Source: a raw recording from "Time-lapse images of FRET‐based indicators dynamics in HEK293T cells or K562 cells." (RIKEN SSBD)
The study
Clustered protocadherins are cell-surface adhesion proteins involved in neuronal self-recognition. Two HEK293T populations, one carrying a FRET donor and one an acceptor on mouse protocadherin ectodomains, were mixed and imaged 24 h later. The collection compares original with optimized linkers and matched with mismatched pairs.

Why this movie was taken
It is one of several close-ups of a donor-acceptor contact for this pair. Donor cells express a γB2γA3 chimera (γB2 with EC2-EC3 from γA3) with mTurquoise2 in EC1; acceptor cells express γB2 with Venus in EC5. Both lack the intracellular domain and have optimized linkers. Two panels show the same 27.6 x 7.2 µm field: top, cyan, donor (405 nm excitation); bottom, yellow, Venus excited directly at 515 nm, not a FRET channel. 60 frames, about 1.04 s apart, 0 to 61.1 s, 0.046 µm per pixel. Between frames 10 (9.3 s) and 11 (10.5 s) a 515 nm pulse was aimed at an undrawn 2.8 µm circle, about 36% from left and 31% from top of each panel. One confocal plane, lightly smoothed, fixed contrast per channel, no drift or fading correction; the brightest acceptor pixels saturate.

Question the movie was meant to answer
Does donor intensity at the targeted spot change after the pulse, as it would if FRET were occurring there?

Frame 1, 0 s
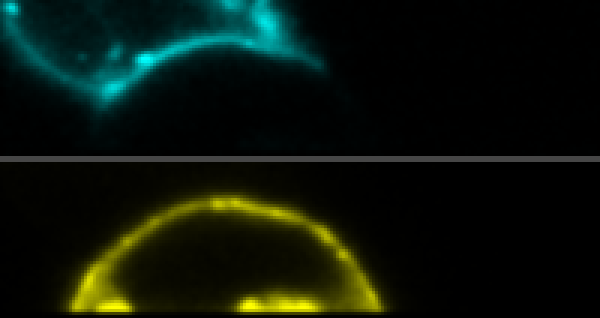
Two HEK293T cells meet here, each displaying a different protocadherin. Clustered protocadherins are known to bind across cells as antiparallel dimers, EC1 against EC4 and EC2 against EC3. In structural work EC1–EC4 supplies largely non-selective affinity and EC2–EC3 most of the specificity (PMC5001838), although γ-isoform specificity is spread over the whole interface (PMC5106212). Here EC1 and EC4 match, but the donor's γA3 EC2-EC3 faces γB2 EC2-EC3, so stable binding should be disfavoured. If dimers do form, mTurquoise2 in EC1 would lie near Venus in the partner's EC5 and could lose energy to it. Destroying Venus with the 515 nm pulse would then release the donor from quenching, and it should brighten locally.

Before the pulse, the rounded acceptor cell sits in a matching hollow of the donor cell, and the two labelled membranes follow the same arc to within about 0.1 µm along most of the contact. Both proteins probably reach the surface, although brighter deposits inside the acceptor cell are probably secretory or endosomal pools. The donor chimera is about 1.8 times brighter along the contact than on the donor cell's membrane facing away from the acceptor cell, which could be accumulation or extra folded membrane. Venus shows no such general enrichment: it steps up by about 60% at the crest, is brightest for about 1 µm and shades off along one side over some 3.5 µm. Neither pattern proves binding, because light microscopy cannot resolve the nanometre gap; this frame is the baseline.

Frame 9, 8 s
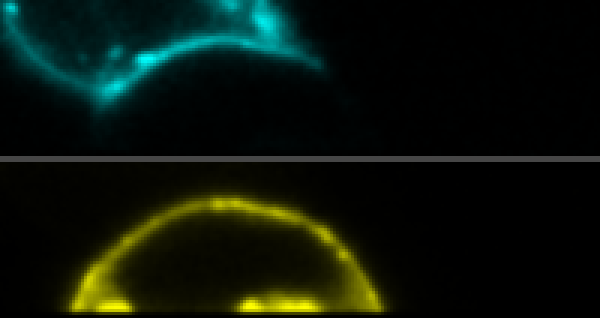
The contact holds steady through these last seconds before the pulse. Both membranes keep the same arc, the donor cell's bright spots stay in place, and mTurquoise2 along the crest shows no change beyond flicker. Venus has dimmed by about 3–4% all along the acceptor membrane, the gradual bleaching expected from the imaging light and too little to matter beside a targeted pulse.

The Venus-rich stretch also persists, including its abrupt start at the crest. Free diffusion would be expected to blur so sharp a step within seconds, so something probably maintains it: a membrane fold, slow-moving clusters, or a trapped pool whose molecules still exchange. mTurquoise2 has no matching step there, so the stretch is weak evidence for binding between the cells. With both cells this still, an abrupt donor change confined to the target would be hard to blame on cell movement.

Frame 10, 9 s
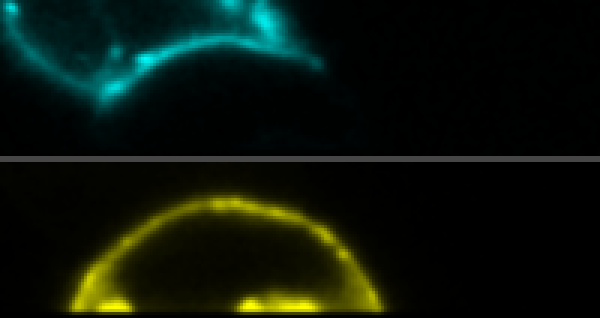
The contact does not change in this last second before the pulse. The mTurquoise2 and Venus membranes keep the same arc, and the Venus-rich stretch persists from the crest. Over the whole baseline the donor at the target has varied by only about 2% between frames, so a rise of more than a few percent that lasts would stand out.

Inside the donor cell, the faint mTurquoise2 punctum looks dimmer than a second ago, but it has wavered by this much throughout the baseline without leaving its place. This is therefore no more than flicker and gives no evidence of transport. It and the brighter punctum beside it are probably secretory or endocytic carriers holding some of the chimera, both nearly stationary so far. The bright deposits at the contact's edge also stay put, so moving compartments are an unlikely source of a false donor signal on the even membrane at the crest.

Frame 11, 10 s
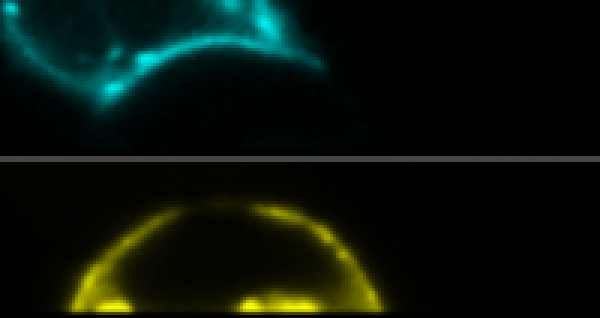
The pulse destroys most of the Venus fluorescence at the crest, so most γB2 molecules there can no longer serve as energy acceptors. Venus falls to about 13% of its earlier level, leaving the acceptor membrane nearly dark over about 3 µm, close to the targeted width, while its flanks stay bright and the cell keeps its shape. This points to bleached chromophores rather than a torn or retracted membrane, and the γB2 proteins probably remain in place. The faint signal left could be surviving Venus or molecules that have already diffused in.

The donor cell gives no clear answering rise: mTurquoise2 at the target reads about 3% above its earlier mean, little more than its frame-to-frame scatter of about 2%. In two contacts of the matched γB2–γB2 pair filmed the same way, the donor jumped by about 34% and 48% in the first frame after the pulse, so dequenching of that size would be obvious here. Few donors were therefore quenched, which fits the mismatched EC2-EC3 disfavouring dimers. A change of a few percent cannot be judged from one frame.

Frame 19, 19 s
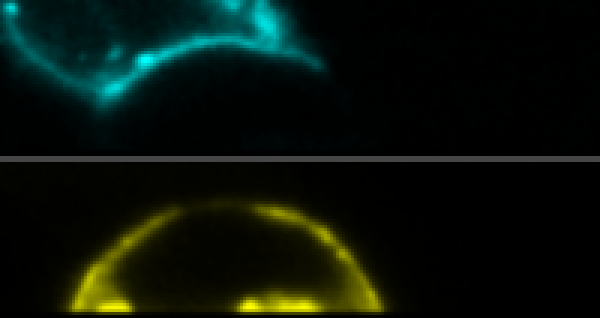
The bleached acceptor membrane barely refills over these nine seconds. Corrected for imaging fade, Venus at the crest rises from about 13% to 16% of its earlier level within a second, then only to about 17%, and the gap does not narrow. This small early gain appears without the edges moving in, so diffusion from the flanks is a poor explanation. More likely, some Venus recovered from a dark state, a known artefact of intense bleaching with fluorescent proteins (PMC4169462), or a small mobile fraction exchanged quickly. With no intracellular domain, binding to the cytoplasm cannot explain why the rest stays put; crowding, ectodomain contacts within the same membrane, or a bleached strip extending above and below the plane could. The earlier Venus-rich stretch may therefore have needed no special anchor to persist.

Acceptors remain depleted, yet mTurquoise2 along the crest shows neither a lasting step nor a slow climb: its average since the pulse is within 1% of the earlier mean, about the uncertainty of that comparison. The slight excess just after the pulse did not last. The donor deposits beside the contact stay in place. This argues further against strong FRET and leaves room only for a change of a few percent.

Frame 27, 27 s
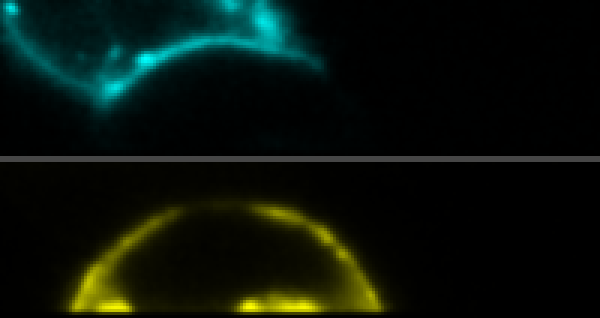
The acceptor membrane at the crest gains no Venus over these eight seconds, so its exchange with the neighbouring membrane remains very slow. About 17 s after the pulse, the dark stretch is as wide as before and both edges are as sharp as before. Membrane proteins diffusing at typical free rates, roughly 0.1 µm²/s or more, would be expected to blur a gap this wide substantially by now. Much of the γB2 is therefore probably hindered. The flanks have also dimmed by a few percent since the pulse, but allowing for that imaging bleaching uncovers no hidden inflow. Slow exchange alone does not show binding to the donor cell.

mTurquoise2 along the crest holds within about 1% of its level before the pulse while its potential acceptors remain depleted, again giving no sign of released quenching. The donor deposit at the contact's corner stays in place, away from the target.

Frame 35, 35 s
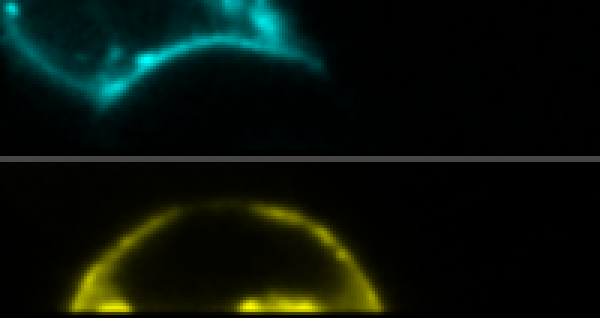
The γB2 acceptors at the crest remain depleted about 25 s after the pulse, with no measurable further return of Venus. A thin line still follows the membrane through the gap at about 17% of its original brightness, once the steady fading of the flanks is allowed for. The contrast between gap and flanks is therefore not softening through inflow; both simply fade together under the imaging light. The edges of the gap have not moved inward, which still fits γB2 that is largely hindered. Delivery from the bright internal pools is not evident, as they stay in place.

mTurquoise2 on the facing donor membrane remains within about 1% of its level before the pulse, so there is still no late release from quenching. The donor deposit at the contact's corner and the neighbouring puncta keep their positions. This prolonged steadiness adds no support for FRET. Donor membrane outside the target has faded by only 1–2%, so donor bleaching could mask no more than a rise of that size.

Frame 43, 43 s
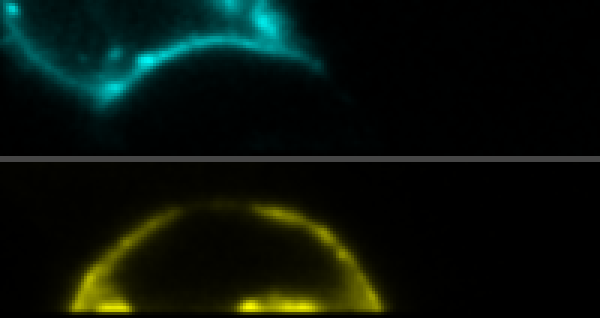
The γB2 acceptors at the crest stay depleted, with no clear Venus gain over these eight seconds. About 33 s after the pulse, the gap still has distinct edges and only a dim line across it. This sharpens an earlier explanation: a bleached strip extending above and below the plane could delay filling of the middle, but would not stop γB2 from blurring the edges along the arc. Most γB2 therefore probably moves very slowly here, whether through crowding, clustering or ectodomain contacts. Gradual imaging bleaching could hide a small mobile fraction, but would not preserve the edges.

Across from this lasting acceptor loss, mTurquoise2 on the crest keeps the same arc and brightness within flicker, still without visible dequenching. The donor deposit at the contact's corner and its neighbouring puncta stay put, with no reshaping beyond flicker. They lie outside the target and say nothing about FRET.

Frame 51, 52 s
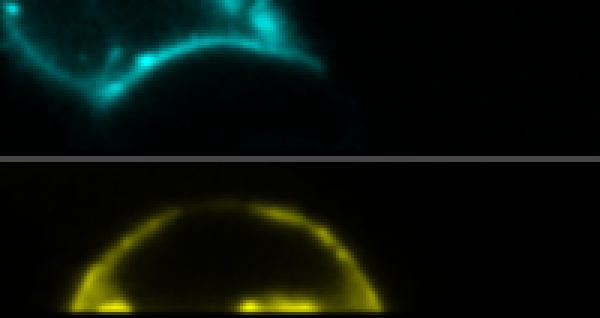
The γB2 acceptors at the crest barely exchange with their neighbours: about 42 s after the pulse, Venus there is still a dim thread between distinct edges. If most γB2 were mobile, edges this well kept would put its diffusion at roughly 0.002 µm²/s or less, some fifty times below typical free rates. A largely immobile population with a small mobile fraction would look the same. Neither identifies the restraint, which could be crowding or contacts within the acceptor membrane rather than grip on the donor cell.

The facing mTurquoise2 membrane remains steady, so donors still show no visible release from quenching.

Inside the donor cell, a punctum near the contact's corner looks joined to the corner deposit in this frame. The faint signal between them has flickered this much before without lasting, so it is not evidence of tubule growth or fusion. The punctum has kept its place since the start, as expected of a tethered carrier or a fixed membrane fold. It lies outside the target and does not bear on FRET.

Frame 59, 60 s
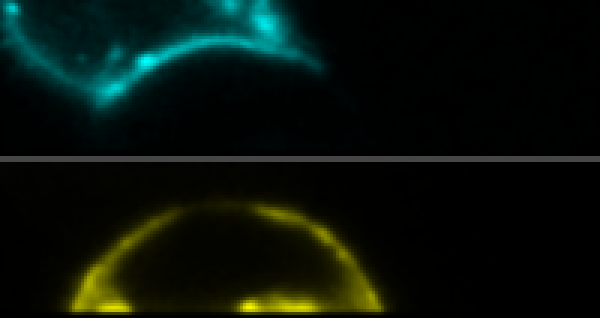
The contact ends the recording much as it was after the pulse, with γB2 acceptors still depleted at the crest about 50 s later. Venus there remains a dim thread between edges that have not measurably moved, so most of the γB2 is still strongly restrained. Cis contacts between neighbouring protocadherins are one possible restraint: γB ectodomains can form cis dimers (PMC5106212), and both constructs keep their ectodomains. This movie cannot test them.

This slow exchange helps the FRET reading: incoming γB2 did not restore the acceptors, so requenching by fresh Venus is unlikely to have hidden a large donor rise. mTurquoise2 on the facing membrane ends within 1% of its level before the pulse, while donor membrane elsewhere has faded by about 2–3%. That leaves room for at most a few percent of dequenching, far below the jumps of a third or more in the matched γB2–γB2 contacts. The result fits the mismatched EC2-EC3, but a membrane gap too wide for binding at this one contact would look the same.

Inside the donor cell, the punctum near the corner stays distinct from the deposit and in the same place.

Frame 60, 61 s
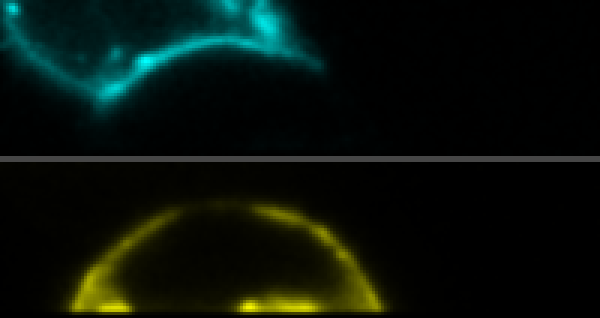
The contact does not visibly change in this final second. Venus-tagged γB2 remains depleted at the crest, with the same dim thread between brighter flanks, and mTurquoise2 on the facing donor membrane keeps its arc and brightness within flicker. The donors therefore end the recording without a visible release from quenching, even though their potential acceptors have been largely missing for about 50 s. This leaves the conclusion where it was: FRET of the size seen in matched contacts is absent at this spot, while a few bound pairs, changing the donor by up to a few percent, could still escape notice.

Inside the donor cell, the punctum and the deposit at the contact's corner stay in place. The faint signal between them differs from the last frame by no more than flicker, so it gives no support for fusion.

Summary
Clustered protocadherins recognise one another across cells through antiparallel EC1–EC4 contacts, with EC2–EC3 of each partner facing each other. In this pair EC2–EC3 are mismatched, so stable binding should be disfavoured. If dimers formed anyway, mTurquoise2 could pass energy to Venus, and destroying Venus should brighten the donor.

From 0 to 9 s, the rounded acceptor cell sat in a matching hollow of the donor cell. The donor chimera was about 1.8 times brighter along the contact than on the donor cell's membrane facing away, while Venus showed no such general enrichment. By 10 s, the pulse had removed about 87% of Venus fluorescence from some 3 µm of the crest, while the acceptor cell kept its shape, so γB2 was probably bleached in place. Venus regained only a few percent, mostly within about a second, and from 19 to 61 s stayed at about 17% between edges that did not measurably move, so most γB2 was probably restrained. Meanwhile the flanks faded by about a fifth from imaging. The facing mTurquoise2 membrane showed no lasting step or climb, and the compartments inside the donor cell stayed in place.

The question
Yes, within limits: the donor at the target does not measurably brighten after the pulse. Between 9 s and 10 s Venus is largely lost at the crest, while mTurquoise2 reads about 3% above its earlier mean in a single frame, little more than its scatter of about 2%. Averaged over the next ten seconds the change is under 1%, and no delayed rise follows up to 61 s while acceptors remain depleted. Donor fading elsewhere was only 2–3%, so at most a rise of a few percent could be hidden. In two matched γB2–γB2 contacts filmed the same way, the donor jumped by about 34% and 48% at once and stayed up; in two other contacts of this mismatched pair, any step was no more than a few percent. Strong FRET is therefore absent here, as expected for mismatched EC2–EC3. Weak FRET from a few bound pairs is not excluded, nor does one contact prove non-binding, since its membranes may be too far apart.

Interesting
1. γB2 exchanges very slowly despite lacking its intracellular domain: the bleached edges persist from 10 to 61 s, implying diffusion of roughly 0.002 µm²/s or less, or a largely immobile population. Persistent gaps also appear in the matched contacts, so the slowness does not need detectable FRET between the cells. Cis contacts or crowding could restrain it. I am confident of the slowness, but not of its cause. Bleaching γB2 away from contacts, and testing cis-interface mutants, would separate donor-dependent from intrinsic restraint.

2. From 0 to 9 s Venus stepped up by about 60% at the crest and shaded off over some 3.5 µm, without a matching donor step. It may be γB2 clustering within the acceptor membrane or a membrane fold. The step is clear, but its nature is uncertain. A separate membrane dye and super-resolution imaging would distinguish these.

3. The donor chimera is brighter along the contact than on the membrane facing away, yet gives no FRET. It may gather there without specific dimers, or the membrane there may be folded or better aligned with the focal plane. The difference is clear, its cause is not. A membrane dye in the donor cell, and the same measurement against acceptor cells lacking protocadherin, would test it.

